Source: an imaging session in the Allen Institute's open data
# While a picture stands still, most interneurons in a walking mouse's visual cortex grow more active

A motionless picture ought to be a fading stimulus. In the primary visual cortex of this mouse, most inhibitory neurons did the opposite of fading. They were quietest about five seconds after a new pattern of stripes appeared. Then, as the mouse walked and nothing happened on the screen, their average activity climbed for twenty seconds or more, until the next pattern knocked it down again. The result was a slow sawtooth, tallest near the cortical surface. Beneath it, deeper interneurons held a steady report of which stripes were on the screen, and that report did not fade either.

Both behaviours are visible because this session comes from the first stage of training on a change-detection task. Later stages flash each picture for a quarter of a second. Here each one simply stayed until it was replaced, sometimes for close to a minute.

## The cells and the task

Cortical inhibition comes from several families of neurons. Parvalbumin (PV) cells inhibit the cell bodies of excitatory neurons, and somatostatin (SST) cells inhibit their dendrites. VIP cells mainly inhibit other interneurons, especially SST cells, which inhibit them in return. Layer 1, at the surface, has its own interneurons among the outermost dendrites. In this 16-week-old male mouse, the calcium indicator jGCaMP8s was targeted to all inhibitory neurons, so the families are mixed and no cell's type is known.

A two-photon microscope followed a column of cortex 400 µm wide at eight depths, from 40 to 310 µm, about nine times a second for an hour. This account concerns 442 cell bodies that stayed in view throughout. Activity is given as ΔF/F, the percentage by which a cell's fluorescence exceeds its baseline, and differences are given in percentage points. Shading and error bars in the figures are standard errors.

The head-fixed mouse walked on a disc, averaging about 3 cm/s, and faced a stationary grating. The grating turned by 90° on 260 occasions, and a lick within a second earned water. Licking too early postponed the change, so gratings lasted from 5 to 55 seconds. For 40 minutes the mouse worked, impulsively but above chance: it answered 93 of 128 scored changes (73%) and 7 of 22 sham changes (32%), at which the grating stayed the same. Then it largely quit, answering 12 of the last 120, although it kept walking.

## 1. Two thirds of the interneurons climb during an unchanging grating

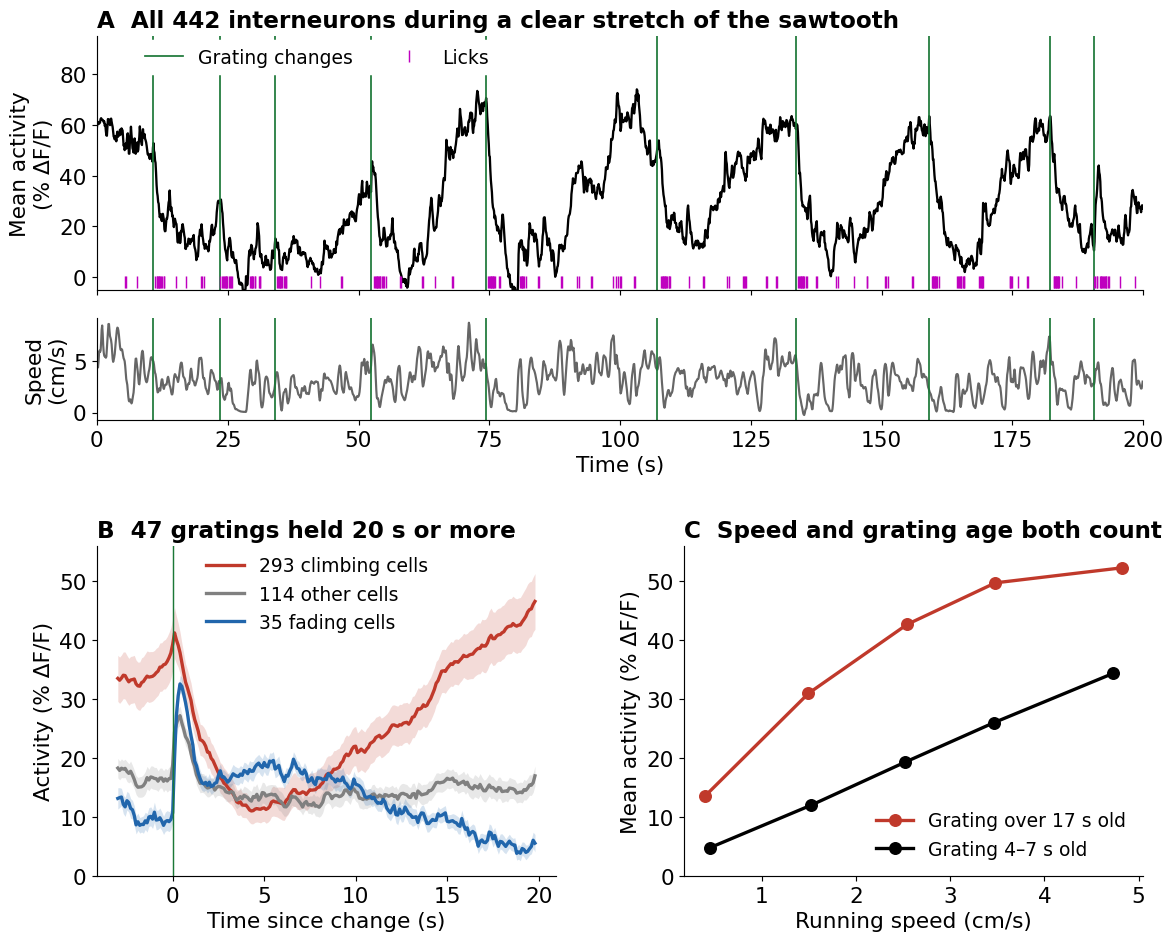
Forty-seven gratings stayed up for at least 20 seconds, 44 of them while the mouse was working and prolonging them with early licks. During these, mean activity rose from 13% ΔF/F at 4–7 seconds to 32% at 17–20 seconds, a climb of 19 points (95% interval 13 to 25). Activity rose in 36 of the 47. In the 17 gratings that lasted over half a minute, it had reached 46% near the 30-second mark.

Of the 442 cells, 293 (66%) climbed by more than they did over arbitrary stretches of the recording. Only 35 (8%) faded. Climbing was a stable trait of a cell: its size correlated at 0.96 between alternate long gratings and at 0.83 between the two stripe orientations. The surrounding mesh of labelled axons and dendrites brightened too, but the fading cells dimmed against that background, and 99% of the climbers still rose with the whole background subtracted.

Walking is the serious rival, because locomotion excites VIP, SST and PV cells during visual stimulation (Pakan et al., 2016). It mattered a great deal here. Walking alone predicted 39% of the variance of mean activity in held-out stretches, and the mouse sped up by about 0.6 cm/s as a grating aged. In the 18 long gratings during which it slowed instead, the climb was only 5 points and not reliable.

Yet speed does not account for the climb. At the same pace of 2–3 cm/s, the cells averaged 19% under a grating 4–7 seconds old and 43% under one more than 17 seconds old. Adding the grating's age to walking raised the predicted variance from 39% to 53%. Between 11 and 15 of the 19 points survived allowance for walking and licking, depending on how shared credit was assigned. Movement and the age of the picture both drive these cells.

The likeliest mechanism is a suppression that wears off. High-contrast gratings suppress many VIP cells, whose contrast preferences are complementary to those of SST cells (Millman et al., 2020). During ten seconds of a drifting grating, VIP and PV cells grow more active while most SST cells decline (Heintz et al., 2022). A fresh grating may therefore recruit cells that hold the climbers down. As that input adapts, the climbers would be freed to follow their movement-related drive. This session does not test those connections.

## 2. A new grating resets the climb, with or without reward

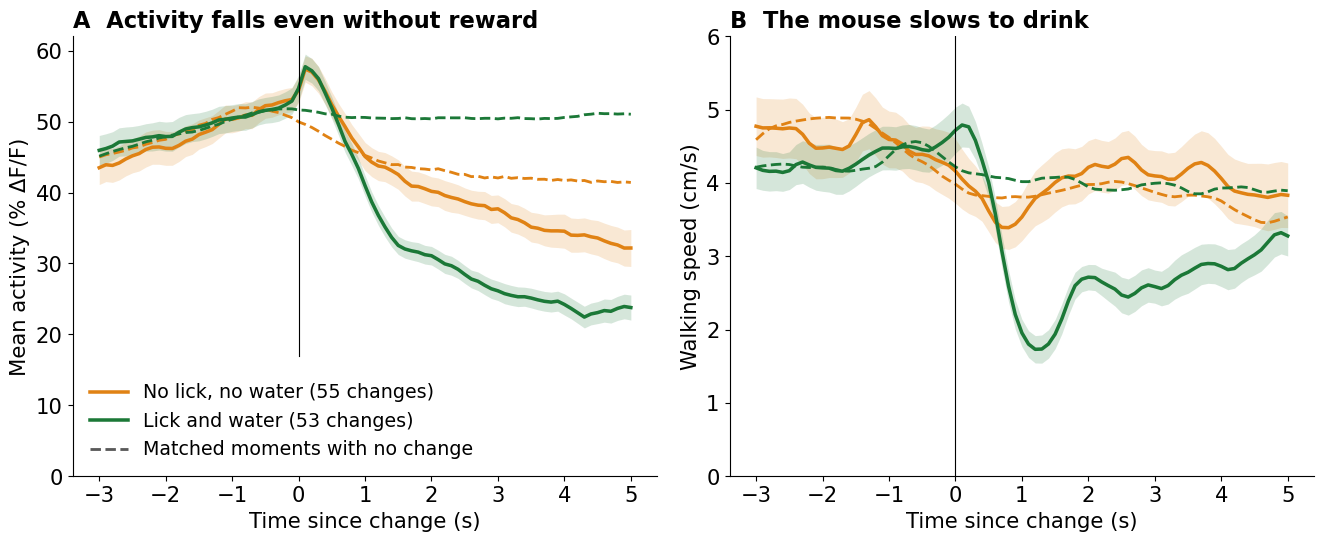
Most long gratings began with a drink, so the sawtooth might have been a cycle of reward and renewed wanting. The changes that the mouse ignored argue against this.

The figure shows changes that arrived when activity was above its median. After 53 rewarded changes, activity fell from 52% to 24% within 3–5 seconds, whereas it stayed at 51% after unchanged moments matched for activity, speed and stage of the session. After 55 changes that drew no lick and no water, it fell from 52% to 34%. Fifty of these came after the mouse had quit, when high activity sank to 42% even without a change, so only about 8 points belong to the new grating (95% interval 2 to 18). The 15 changes ignored while the mouse was working, whatever their starting level, lowered activity by 16 points beyond their matched moments.

The fall was far quicker than the rise. After gratings older than 15 seconds, the climbers completed half of their drop in 1.4 seconds, a figure that includes the time calcium takes to clear. The deeper fall after reward came with a sharp pause to drink, and the difference disappeared once speed and stage of the session were allowed for. Slowing did not explain the unrewarded reset, which remained against moments followed by the same pace.

The two ends of the session, when the screen was presumably blank, offer one observation each of suppression by stripes. The first grating brought the climbers from 40% to 15% before any water had been delivered, though the mouse also slowed. When the task ended, they rose from below baseline to 40% while the mouse stood still. In its few pauses under gratings more than 17 seconds old, they averaged under 10%, so even an old grating seems to restrain them.

Reward itself recruited almost no interneurons. While the mouse was working, only a handful of cells were more active 1–3 seconds after rewarded changes than after missed ones, whereas 95 were less active, many in step with the slowing. This is unexpected, because reward activates most VIP cells across the cortex during early learning of an auditory task (Szadai et al., 2022). Here water always came with a new grating and usually with a pause in walking, and those two suppressive influences may have hidden a reward signal.

## 3. Climbing trades off against bursting, and the balance shifts with depth

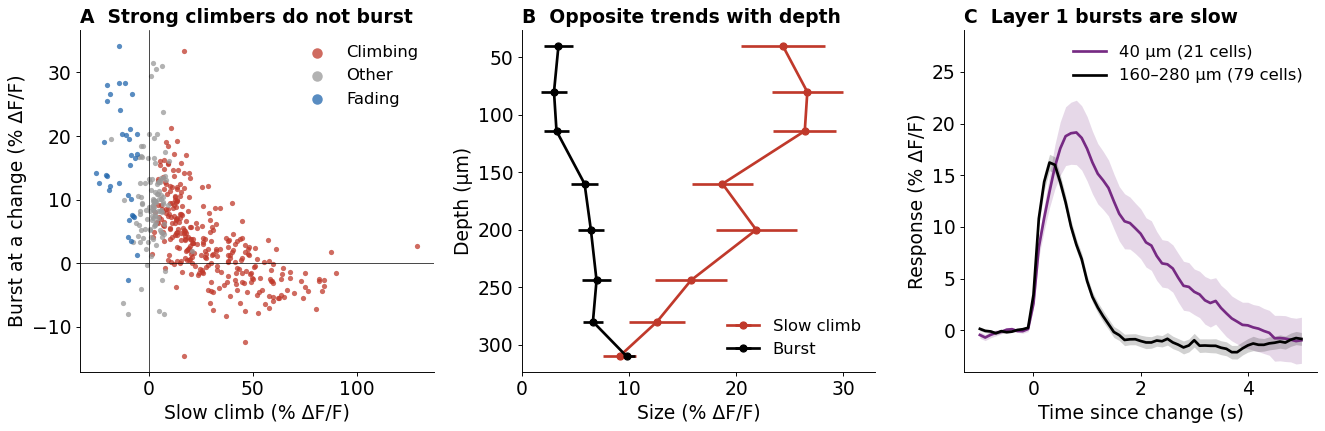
Before the reset took hold, each change set off a brief burst that began within about 50 milliseconds. In the first half second, 287 cells (65%) increased their activity and 77 (17%) decreased it. The weaker bursts may be borrowed from surrounding tissue, since 207 cells still burst with the whole background subtracted.

The more a cell climbed, the less it burst. Measured on separate trials, the two had a rank correlation of −0.69, and the relation was negative at all eight depths. Of the 77 cells that a change immediately suppressed, 73 were climbers. Of the 35 fading cells, 34 burst, and the group's average burst was 19 points against 2.5 for the climbers. The cells form a continuum, with 150 doing some of both.

Depth partly set a cell's place on that continuum. At 40–114 µm, the average cell climbed by 26 points and burst by 3. At 244–310 µm, it climbed by 12 and burst by 8. The share of bursting cells rose from 48% in the upper group to 81% in the lower. A change of picture therefore briefly shifts inhibitory activity downward, toward the layers that receive most of the input from the thalamus, and a long wait shifts it back toward the surface.

This probably reflects which families live where. VIP cells are concentrated in the upper layers, while PV and SST cells become more common below. The fading cells behave as the suppressors proposed above should, but they could equally be fellow recipients of an adapting input.

A similar trade-off is known from trained mice viewing flashed images. There, VIP cells that ramp up between familiar pictures are suppressed when a picture arrives (Garrett et al., 2020). The present session shows such an opposition at the first stage of training, with no flashes or blank gaps, and stretched over tens of seconds.

## 4. Calcium bursts last longest in layer 1

The cells at 40 µm, in layer 1, were divided. Thirty-four of 57 climbed, 8 faded, and 21 gave a burst that peaked above 10 points. Those bursts peaked at a median of 0.6 seconds and did not fall to half until 2.0 seconds. The 79 comparable cells at 160–280 µm peaked at 0.3 seconds and had fallen to half by 0.8 seconds. Cells at 80–114 µm and in the deepest plane lay in between.

The long layer 1 response also followed changes that the mouse missed, so it was not produced by licking. Much of it may be slow calcium clearance, however: firing inferred from the fluorescence fell to half at 0.6 seconds in layer 1, against 0.4 seconds below. Layer 1 contains NDNF interneurons, which deliver prolonged inhibition to the outer dendrites of excitatory cells (Abs et al., 2018). If these are the cells seen here, a new picture would bring a quick pulse of inhibition in the deeper layers and a somewhat later, longer one in the dendritic tufts.

## 5. Interneurons distinguish gratings of the same orientation, and keep doing so

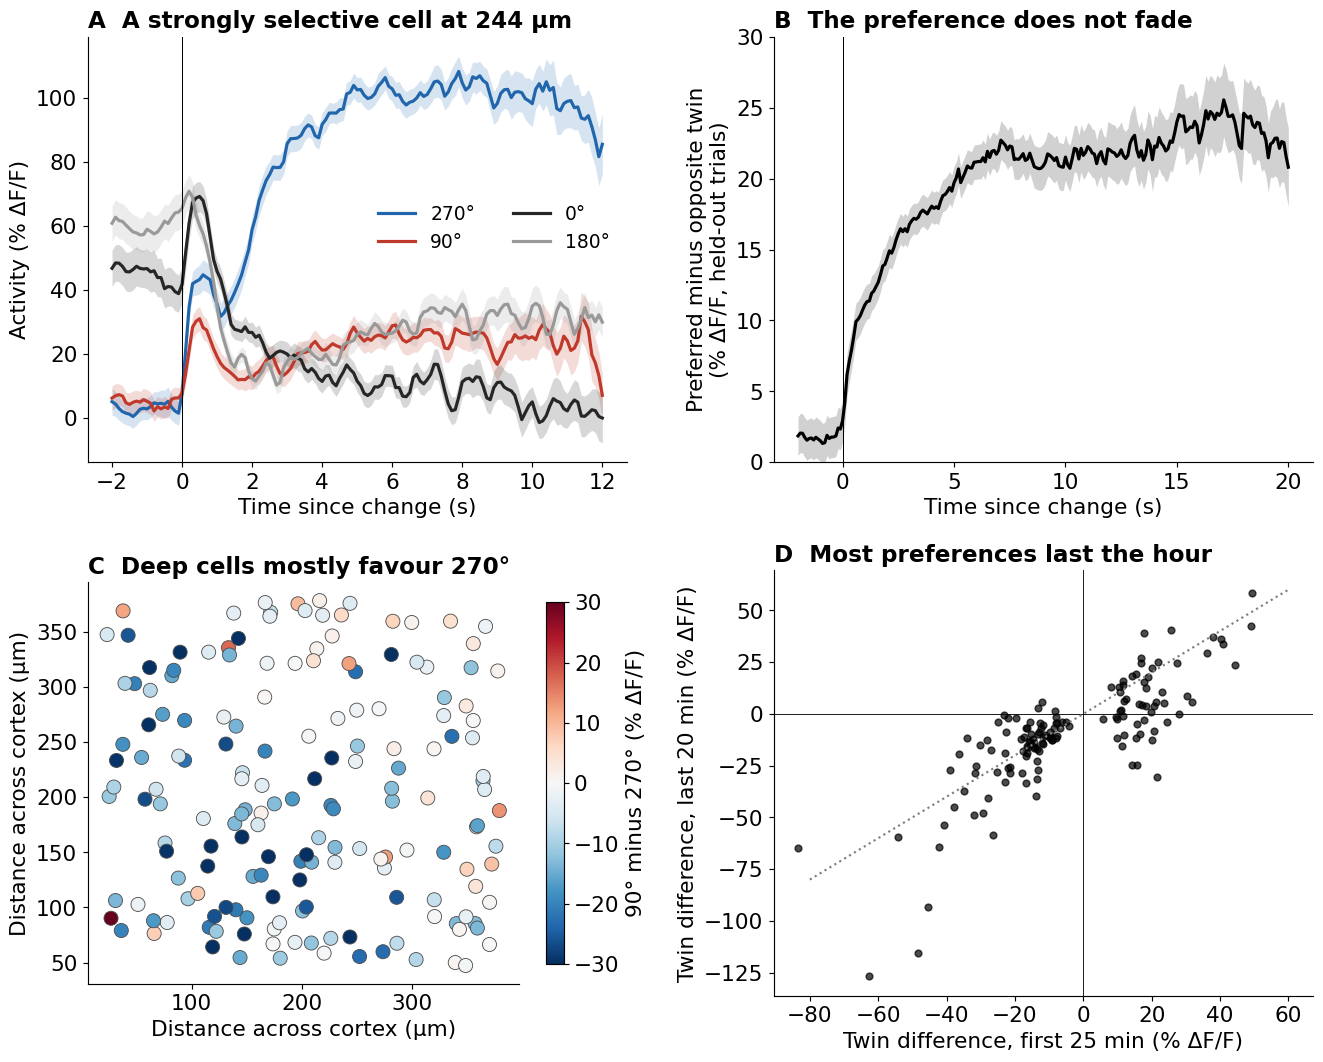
The four gratings were set at 0°, 90°, 180° and 270°. A stationary grating turned through half a circle keeps its orientation, so the four form two pairs of twins. Twins presumably differ only in where the light and dark stripes fall, although the images were not available to confirm this. The task never asked the mouse to tell them apart.

The interneurons told them apart anyway. At 2–5 seconds after a change, with walking allowed for, 296 cells (67%) distinguished the twins of at least one pair, typically by 13 points. With the grating sequence shifted out of register, fewer than one cell did so on average. Orientation mattered nearly as widely in inferred firing (55% of cells, against 64% for twins), though less in the sluggish fluorescence (36%). Twin preference was commonest in deep cells, reaching 81% at 244–310 µm against 53% at 40–114 µm. Subtracting the whole background left 290 selective cells.

This signal did not adapt away. Among the most reliably selective cells, the advantage of the preferred twin on held-out trials was 20 points at 4–7 seconds and 23 points at 17–20 seconds. One second of population activity identified which of the four gratings was present 98% of the time at both ages. Knowing only that orientations alternate would give 50%, and the mouse's walking and licking gave 27%. The pattern was also the same one throughout: a readout learned from 3–5 seconds named 46 of 48 gratings correctly at 19–20 seconds.

Deep cells largely agreed about one pair. Of those that distinguished 90° from 270°, 98 preferred 270° and only 10 preferred 90°, whereas superficial cells split 27 to 36. Between 0° and 180°, deep cells divided about evenly. Their preference also changed weakly across the field for each pair (correlations with position of 0.2–0.3), and the two gradients ran roughly at right angles. The surrounding mesh showed the same gradients far more clearly (above 0.8).

Such gradients are what perpendicular stripes should produce on a map of visual space. The standard grating for this task has stripes about 12° wide (Garrett et al., 2020), so neighbouring cells will often look at the same stripe. Mouse visual cortex also contains patches dominated by responses to light or to dark (Tring et al., 2022). A plausible guess is that deep interneurons pool local inputs and so inherit a lasting report of the nearby stripe or edge. Small eye movements could keep refreshing it. Whatever its source, this persistence limits the explanation of the climb: if something adapts, it is not the whole visual input.

## 6. The cells keep their bursts and preferences after the mouse quits

The burst did not predict what the mouse would do. Among bursting cells it averaged 10.4 points for changes answered during the working period, 10.8 for changes missed in that period, and 9.9 for changes missed after the mouse had quit. The height of the sawtooth was no more informative, standing at about 34% before both answered and missed changes. Failures to respond therefore probably arose beyond this circuit's registration of the change.

Preferences were largely stable too. Of 141 cells with a twin preference in the first 25 minutes, 120 (85%) leaned the same way in the last 20. A readout learned in the first 20 minutes identified 92% of gratings in the last 20, despite a drift in focus of 2–10 µm. The burst did shrink early on, from 13 points in the first 13 minutes to about 10 thereafter, but it showed no reliable trend over the whole hour.

The previous grating left little mark. The burst averaged 10.1 points after gratings shorter than 9 seconds and 10.7 after those of 15 seconds or more. The fading cells were an exception, jumping by 16 and 22 points respectively, largely because they started from lower down. The previous grating's twin signal decayed from 20 points to 6 within 1–2 seconds and was gone by 5–7 seconds. Inferred firing showed no such persistence, so this tail is probably lingering calcium.

## Is the climb also an expectation?

A signal that grows during a wait invites the reading that the cortex anticipates the next event. Two observations weigh against anticipation of water. The working mouse licked less as a grating aged, from 0.71 to 0.46 licks per second. The cells also seemed to climb after it had quit, by a barely reliable 12 points between 3–6 and 10–12 seconds in the 15 missed gratings that lasted long enough.

Anticipation of the picture is harder to dismiss. The climb came sooner when recent gratings had been short-lived, a modest effect (p = 0.02) among many examined. Late in the hour, when changes came about every eight seconds, activity rose 7 points more after a sham change than at other moments of equal grating age. That rests on only 12 events, and it was not reliable earlier in the session. The climb also grew from 7 to 20 to 34 points across thirds of the working period, but the mouse's growing tendency to speed up could explain about half of that trend.

No pupil measurement was available, so arousal that builds without showing in the mouse's pace remains a possible contributor. Excitatory cells were not recorded, and if many climbers are VIP cells, their rise could mean less inhibition of excitatory neurons. In this one mouse, walking was the strongest measured influence on upper and deep cells alike, but they also carried two lasting signals about a still picture. Which picture it was explained more of a deep cell's variance (12%, against 5% in upper cells). How long it had been there explained more of an upper cell's (11%, against 5% in deep cells).

